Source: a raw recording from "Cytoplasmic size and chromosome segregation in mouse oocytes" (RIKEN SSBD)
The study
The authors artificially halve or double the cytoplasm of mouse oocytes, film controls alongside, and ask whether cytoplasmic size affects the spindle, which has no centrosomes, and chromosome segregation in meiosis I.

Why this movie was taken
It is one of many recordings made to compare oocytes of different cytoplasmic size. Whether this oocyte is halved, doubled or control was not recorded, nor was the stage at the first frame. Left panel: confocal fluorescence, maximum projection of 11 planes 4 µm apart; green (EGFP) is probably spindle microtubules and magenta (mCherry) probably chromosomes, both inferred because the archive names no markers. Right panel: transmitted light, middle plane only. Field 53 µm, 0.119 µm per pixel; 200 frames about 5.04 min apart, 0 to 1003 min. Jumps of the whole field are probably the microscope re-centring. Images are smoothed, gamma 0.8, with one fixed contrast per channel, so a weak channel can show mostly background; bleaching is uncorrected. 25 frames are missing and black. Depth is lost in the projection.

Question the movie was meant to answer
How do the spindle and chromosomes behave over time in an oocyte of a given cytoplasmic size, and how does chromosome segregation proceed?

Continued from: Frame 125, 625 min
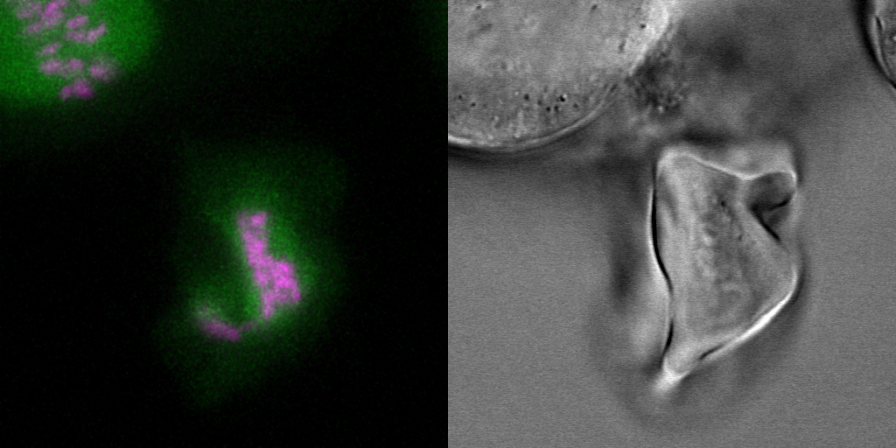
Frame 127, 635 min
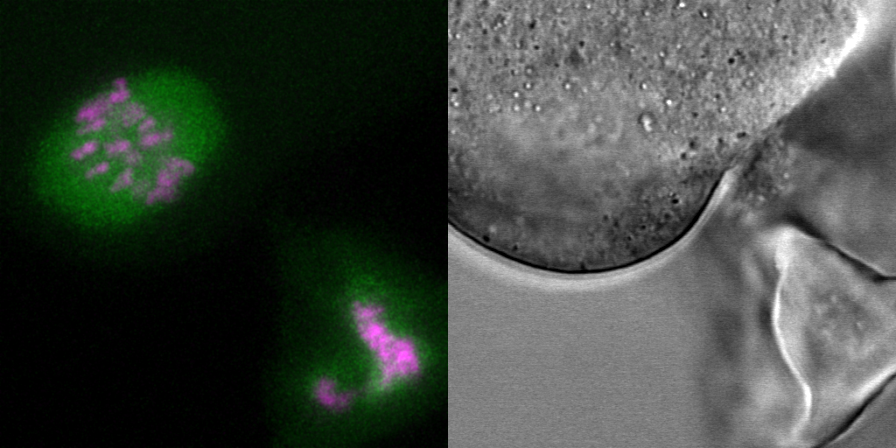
The oocyte keeps its chromosomes in a broad equatorial belt of the meiosis II spindle, which looks like late prometaphase rather than a settled metaphase II. With the whole spindle back in view at 635 min, it is a barrel about 23 by 16 µm whose broad ends contain no chromosomes. The belt is about 10 µm deep, with crowded bodies on both flanks. Several central chromosomes are drawn out along the spindle axis, as expected if sister kinetochores are pulled toward opposite poles. The added depth since 620 min could be an obliquely viewed plate or incomplete congression; no sister sets separate.

The polar body's chromatin stays a condensed, uneven rod, while its tail curls into a hook and the link fades to near background. Denser marker signal still hugs the rod, so a few microtubules probably persist, perhaps stabilised by chromatin. Granular material still sits between polar body and oocyte, leaving a residual stalk possible.

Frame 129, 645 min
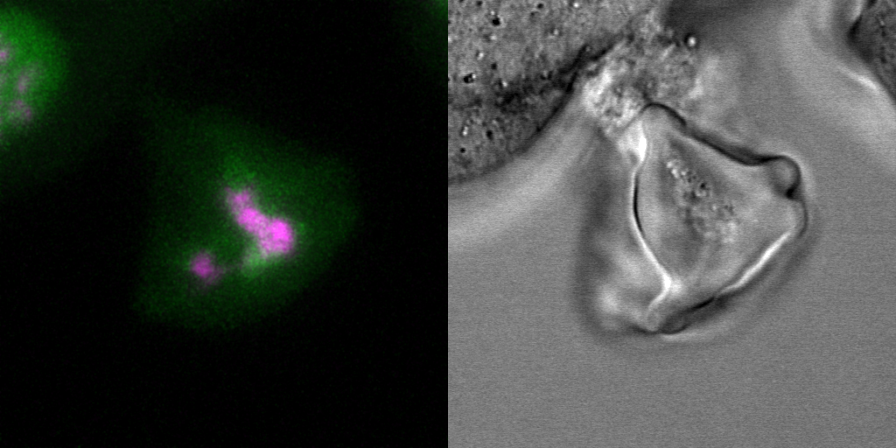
The polar body keeps its condensed chromatin but does not build a second spindle, while the oocyte's meiosis II spindle passes largely out of view. At 640 min the oocyte's chromosomes form an open ring within the microtubules, which fits the equatorial belt seen more nearly down the spindle axis and favours obliqueness as part of its depth at 635 min. No sister separation is visible.

In the polar body, the hooked tail rounds into a compact body about 3–4 µm across, still roughly 9 µm from the rod. Its chromosomes have probably collapsed together rather than been pulled farther away. A small microtubule patch persists beside the rod's near end, perhaps stabilised by chromatin.

The whole polar body is now visible, about 27 µm across, with granules grouped near the chromatin, creased edges and a bleb about 4 µm wide. Material still bridges the gap to the oocyte. Its inner part carries diffuse marker at roughly 70% of the oocyte's cytoplasmic level, so a polar-body lobe or stalk reaches toward the oocyte, although overlap in depth could mimic contact. The frayed vesicles beside it carry little marker and may be debris. Abscission remains unproven.

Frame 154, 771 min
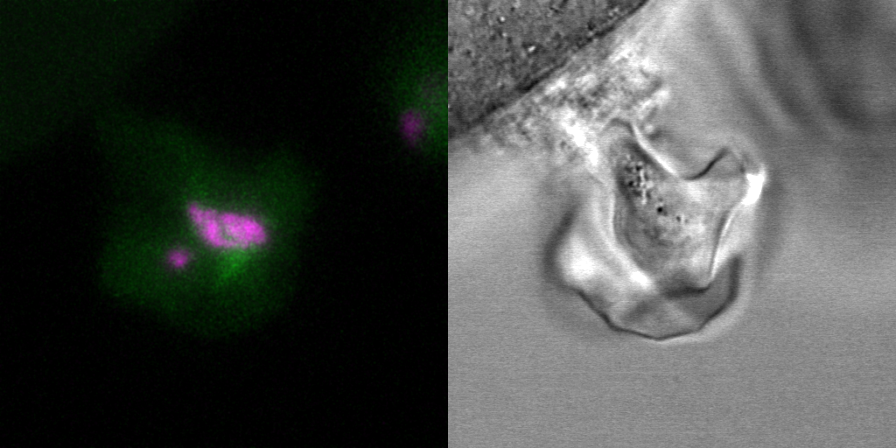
The polar body settles into a quiet state with condensed chromatin and a small remnant of microtubules, still without a bipolar spindle. Its chromatin rod shortens and broadens into a plate about 9 µm long by 706–731 min, mottled inside, as expected of packed chromosomes; turning may contribute. The stray body stays separate and changes little in size, but drifts closer, its centre moving from about 8 to 7 µm from the plate's centre between 665 and 771 min, through residual pulling, cytoplasmic movement or plate shortening. The microtubule patch becomes a small fan extending from the plate on its side away from the oocyte, probably chromatin-stabilised.

The polar-body cortex now changes over tens of minutes. The granular lobe becomes concave as a clear compartment bulges beyond it; marker signal there favours cytoplasm, though focus may differ.

Diffuse marker continues from the polar body to the oocyte's edge throughout, so a lobe or stalk still reaches the junction, while the frayed, vesicular material beside it carries little marker and is probably debris. Whether the cytoplasm is continuous cannot be told in projection. The meiosis II spindle is out of view from 665 min. Chromatin with microtubule signal entering on the far side at 771 min probably belongs to another cell.

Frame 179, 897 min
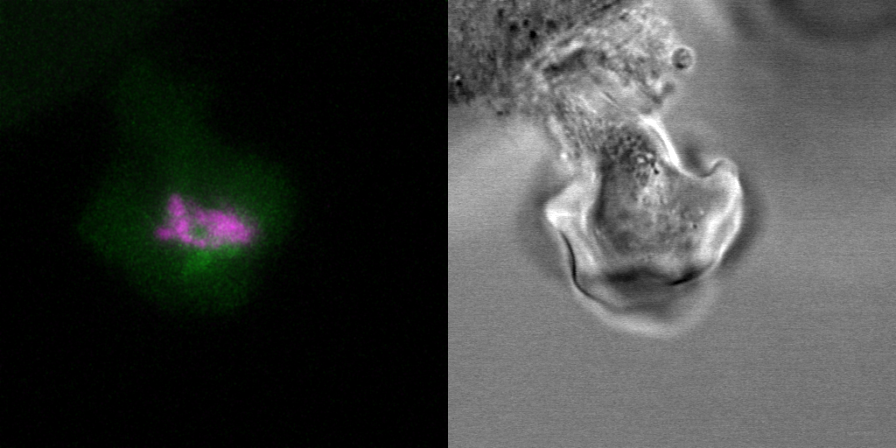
The polar body is gathering its stray chromatin back into the main mass as that mass loosens. The stray body closes a gap of roughly 2–3 µm, nearly touches the plate by 811 min, meets it by about 867 and is hard to tell apart from it by 897, so the earlier displacement was not permanent. Residual microtubules or cytoplasmic movement may bring them together, though overlap in depth could mimic joining. The compact plate becomes a lumpy, open cluster about 12 µm long including the stray body, with a central gap. Partial unpacking or turning could explain this; no smooth nucleus forms. The microtubule fan dims without becoming bipolar, partly perhaps through bleaching.

The granular cytoplasm of the polar body looks continuous with the inner material toward the oocyte, and the diffuse marker there narrows into a lobe by 897 min as the polar body's outline changes. This supports a polar-body lobe or stalk at the junction, although continuity with the oocyte, and hence incomplete abscission, is unproven. The oocyte's spindle remains out of view.

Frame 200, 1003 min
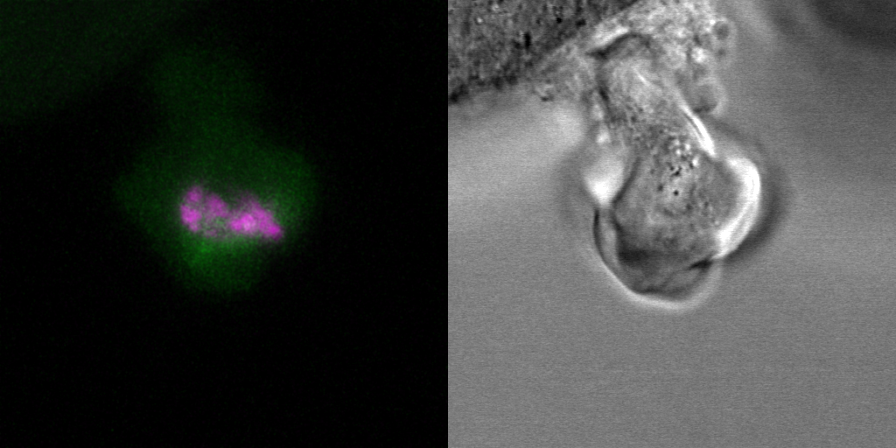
The polar body persists as a slowly remodelling compartment, with no second division and no smooth nucleus through the final frame. Its chromatin stays about 12–13 µm long but rearranges, mostly by 968 min, into two lumpy groups joined by a thinner middle, one with a ring-like open interior. The stray body cannot be told apart, so its rejoining lasts at least in projection. The groups do not move apart, making loosening or turning likelier than segregation. Beside them, the residual microtubules shrink to a weak patch in diffuse signal, probably through disassembly and bleaching.

Diffuse marker fills a stubby lobe with a rounded end that abuts the oocyte. Between them the signal dips only to about 70% of the oocyte's cytoplasmic level, never to background, so two touching or overlapping compartments and a narrow open bridge both remain possible. Frayed vesicular material around the lobe lacks clear marker signal, so some debris is likely. The granules spread from the neck-side cluster into the main body, and the flanking bulges draw in slightly, suggesting slow cytoplasmic mixing and cortical relaxation.

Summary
A mouse oocyte builds a spindle without centrosomes, pulls paired homologues apart and confines one set to a small polar body. Here the nucleus was intact at 55 min and gone by about 70. Microtubules grew among the chromosomes, and the mass elongated to about 36 µm by 151 min with its bivalents still scattered. One spindle pole came within about 5 µm of the cortex by 176–181 min, and most bivalents gathered at the equator by 338–368, as the spindle shortened to about 28 µm, though one lay off it at 433–464. Anaphase began at 469–474 min, roughly 7 h after nuclear breakdown, probably through separase cleavage of arm cohesin. Homologue sets moved about 27 µm apart by 489 min. The spindle swung toward perpendicular and one set entered the polar body by 494–504 min. Separation paused near 31 µm, then rose from 534 min to about 40 µm by 570 as the midzone narrowed and disassembled by 580. The oocyte built a meiosis II spindle without visible nuclear reformation, with an equatorial belt by 615–640 min, before leaving view. The polar body kept condensed chromatin without a bipolar spindle to 1003 min; its complete abscission was not shown.

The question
The movie answers this partly. It clearly shows spindle assembly (71–151 min), gathering of bivalents (192–368 min) and separation of two homologue sets (469–489 min) without a visible laggard or bridge. Alignment was incomplete or unstable, although spindle tilting exaggerated some movement; the off-equator bivalent did not prevent anaphase. The small body beside the retained set probably joined the meiosis II spindle by 580 min.

Correct segregation is unproven: overlap in projection prevents a full chromosome count, and homologues cannot be identified. The oocyte has one nucleus and about 19 countable bivalents, so it is not a fusion of two nucleated oocytes, as another recording of the set (two nuclei) appears to be. Because its size class was not recorded and most of its outline is out of view, one cell cannot show any effect of cytoplasmic size.

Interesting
1. Two cortical bulges appeared over a nearly parallel spindle by 474–489 min, but only one became the polar body, and not the initially clearer one. In meiosis II, both chromatid sets attract the cortex and rotation selects one without predetermination (PMC8448345); the same may apply in this meiosis I. The transient bulge is moderately certain, its cause less so. Imaging F-actin and active Cdc42 while perturbing RanGTP or myosin II would test this.

2. The polar body's chromatin developed a tail and a stray body (585–645 min), which rejoined the main mass in projection by about 867–897 min, while the oocyte built a second spindle. In two other recordings of the set, microtubules again enveloped the polar-body chromatin, so the lack of a second spindle is not universal. The compartments may differ in Cdk1 activity or spindle factors. The divergence is clear, but rejoining is only moderately certain. A Cdk1 sensor with isotropic three-dimensional imaging would help.

3. A ring 4–5 µm across lay on the oocyte side of the midzone at 544 and 559 min and was gone by 570. It could be the ball-like oocyte side of the asymmetric midbody known from other mouse oocytes (PMC10654508). Confidence is low to moderate; labelled PRC1 and MKLP1, with a membrane marker to time abscission, would test it.

